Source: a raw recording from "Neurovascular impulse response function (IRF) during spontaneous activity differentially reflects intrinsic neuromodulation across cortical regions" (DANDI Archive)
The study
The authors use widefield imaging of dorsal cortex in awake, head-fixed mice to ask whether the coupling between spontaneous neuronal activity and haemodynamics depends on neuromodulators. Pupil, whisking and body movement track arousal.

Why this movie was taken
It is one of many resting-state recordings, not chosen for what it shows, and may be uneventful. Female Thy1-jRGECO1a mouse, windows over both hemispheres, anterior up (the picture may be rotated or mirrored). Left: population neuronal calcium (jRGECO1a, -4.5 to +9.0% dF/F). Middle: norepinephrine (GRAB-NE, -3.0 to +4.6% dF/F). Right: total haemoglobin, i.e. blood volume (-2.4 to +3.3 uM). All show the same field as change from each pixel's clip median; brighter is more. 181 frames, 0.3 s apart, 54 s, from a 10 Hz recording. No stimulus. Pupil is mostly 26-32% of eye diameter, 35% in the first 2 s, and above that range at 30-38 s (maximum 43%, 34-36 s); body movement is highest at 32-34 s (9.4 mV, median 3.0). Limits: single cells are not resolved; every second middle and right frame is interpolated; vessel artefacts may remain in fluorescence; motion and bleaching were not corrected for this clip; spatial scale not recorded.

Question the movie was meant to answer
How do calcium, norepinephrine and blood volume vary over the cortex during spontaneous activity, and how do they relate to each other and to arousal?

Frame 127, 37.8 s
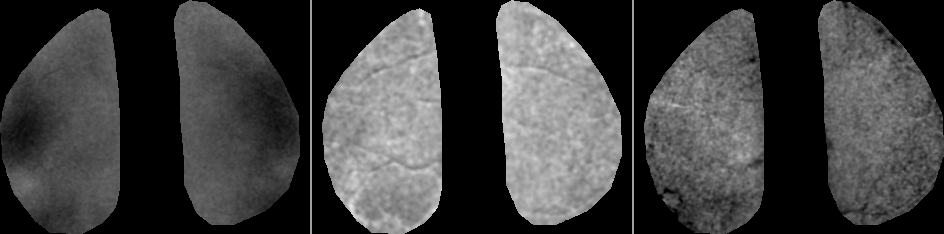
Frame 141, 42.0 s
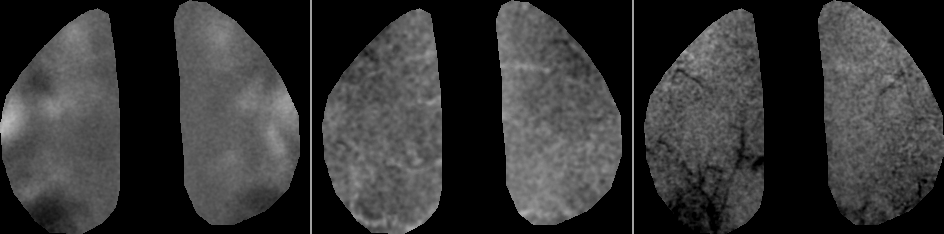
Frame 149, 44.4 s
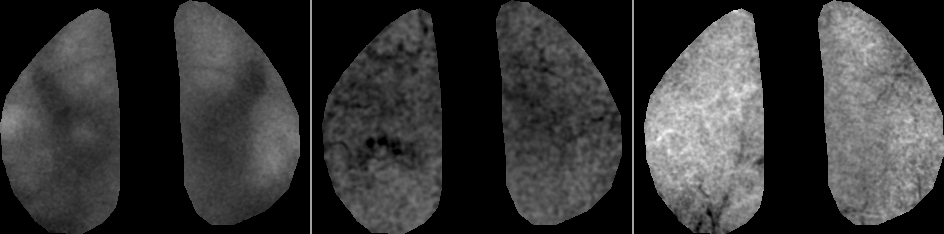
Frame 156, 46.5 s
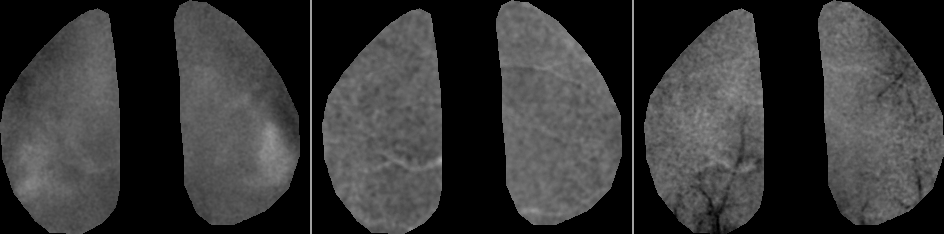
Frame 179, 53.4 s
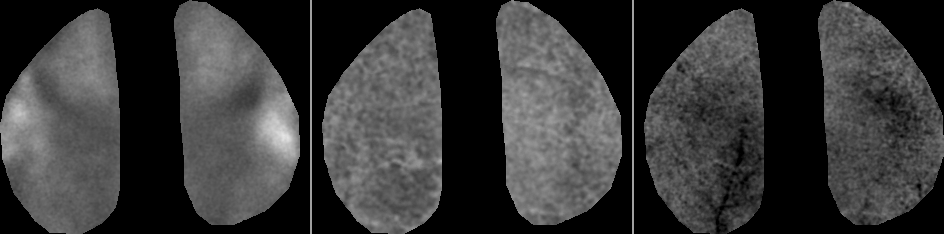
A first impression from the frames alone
Separate surface vessels switch from bright to dark around the arousal and mostly stay dark for about 15 s. Seen: the posterior trunk is mostly brighter than its surroundings from 10.5 to about 35 s, faintly dark at 36.9 s, and clearly dark to 54 s. The opposite anterolateral tree, bright at 18.3-19.8 and 24.6 s, is dark at 38.4, 46.5 and 50.7 s. A posterolateral vessel there is bright at 26.1 s and dark at 41.4-46.5 s. The notes report only the trunk. The trunk was also dark at 1.5-9.3 s, after the wide pupil at the start. Inference: arousal may leave a slow change in vessel filling that outlasts the pupil change, perhaps noradrenergic tone. The median baseline forces balanced signs but does not force them to cluster in time. A small lasting brain shift after movement is the main rival.

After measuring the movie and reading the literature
Outlying brain vessels lose blood after brief arousal
In both recordings of one mouse, separate branching vessels on the brain surface switched together from holding extra blood to holding less around a burst of arousal, and in the one clip long enough to follow they stayed that way for at least 16 seconds after the pupil had shrunk back.

Tests that could not be run come first. Raw reflectance was unavailable, so frames were not registered on raw images and arteries were not separated from veins by oxygenation. The full ten-minute recordings and the adrenergic-blockade recordings were not available, so event averages and cause are untested. One test went partly against the claim: the dark state also exists at the clip's start.

What is seen is a coordinated switch. Between about 10 and 36 s, four branching vessel trees over both hemispheres hold more haemoglobin than the tissue beside them. Around and just after the pupil maximum they reverse, 4 of 4, and remain dark until the clip ends at least 16 s later. Without hand-drawn boxes, 13 of 14 bright segments become dark. Arteries over the activated central cortex brighten strongly and then only return to baseline, while a presumed vein moves the opposite way.

Could the processing make this? Subtracting each pixel's median sets where zero lies, so bright and dark periods must balance; it cannot create the step or its shared timing. Choosing vessels because they are bright favours later negative values, but in rec_16137907 the same selection gives 0 of 10 segments below -0.1 uM. Interpolation is excluded, since odd and even frames agree. Shift and defocus regressors leave the step almost intact, and there is no matching fluorescence step. The 54-s excerpt does limit the claim: duration beyond 16 s and recovery are unknown.

The same 4 of 4 trees switch in the other recording of this mouse, with step maps matching at r = 0.60. That makes two arousals in one mouse, and persistence in one. Other mice do not extend it: the mutant-sensor mouse shows a mostly transient dip not much beyond its ordinary troughs, one movie is brief, one is negative and one has no clear arousal.

In both clips of this mouse most of these segments begin dark, 9 of 14 and 9 of 13, then brighten, then go dark. The simplest account is therefore that the trees dilate during quiet, perhaps drowsy rest and constrict at arousal. The nearest known work, PMC7758068, reports just such a constriction on waking. What is left as new is the spatial selectivity, and that pupil size is the same before and after (29.7 against 28.8). Arterial identity, narrowing, drowsiness and noradrenaline are inferences. The deciding test is to average vessel contrast around every dilation in the full recordings, with vessel type identified.

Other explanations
Return from drowsy dilation rather than new constriction: about 60% (the two overlap). For: dark-bright-dark order in both clips. Against: pupil equal before and after; no EEG or EMG to decide.
Slow drift or alternation unrelated to arousal: about 20%. For: two events in one mouse; dark state at clip starts; 0 of 10 in rec_16137907. Against: 12-s-before/after counts peak near arousal in the main clip.
Post-activation undershoot: about 15% as sole cause. Known at 2-4 s (PMC12604857). Against: least in the arteries that dilated most (-0.13, -0.12) and lasts at least 16 s.
Dural or draining-vein emptying for the trunk: about 15%. Known with locomotion. Against: bright during peak movement (33-36 s) and co-varies with branching trees. Vessel type unproven.
Lateral shift or defocus: about 5%. Against: symmetric profiles, no fluorescence step, steps survive regressors. Those templates are themselves HbT maps, so true registration on raw images remains undone.

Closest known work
NEAREST: PMC7758068 (passages opened). Pial arterioles and HbT rise in sleep and fall within seconds on waking. Same: arousal-locked, rapid loss after a dilated period. Left as new: the map of which trees switch together in both hemispheres while central activated arteries only return to baseline, without scored sleep and with equal pupil before and after.
PMC11931294 (passages opened): locomotion causes early HbT loss in draining and meningeal veins, scored 0-5 s from onset. Differs: here loss follows the movement and persists.
PMC4181491 (opened): dural vessels mostly constrict and pial vessels dilate during locomotion. Differs in timing.
PMC12604857 (passages opened): undershoot at 2-4 s; suggests that NE tonically constricts vessels. Differs in duration and place.
PMC12692548 (passages opened): review of noradrenergic vasomotion, mainly sleep; no such map in the passages read.

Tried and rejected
Lagged correlation with pupil (-0.58 at +9 s, +0.48 at -3 s): one event dominates, not used. Generic step-size scan: mixes arteries and veins. First rec_16137907 threshold selected no bright pixels; repeated lower. My earlier reading of the mutant-sensor mouse (9 of 9 segments) as a repeat was narrowed after sliding-window controls showed similar but smaller troughs without arousal. The 12-s split in rec_16137777 found nothing at arousal (2 of 2 segments at 40 s, 0 found at 42 s), because its pre-window averages away the trees and its post-window mixes the central dilation. The early dark map correlates only 0.23 with the late one. One search was refused at the limit.

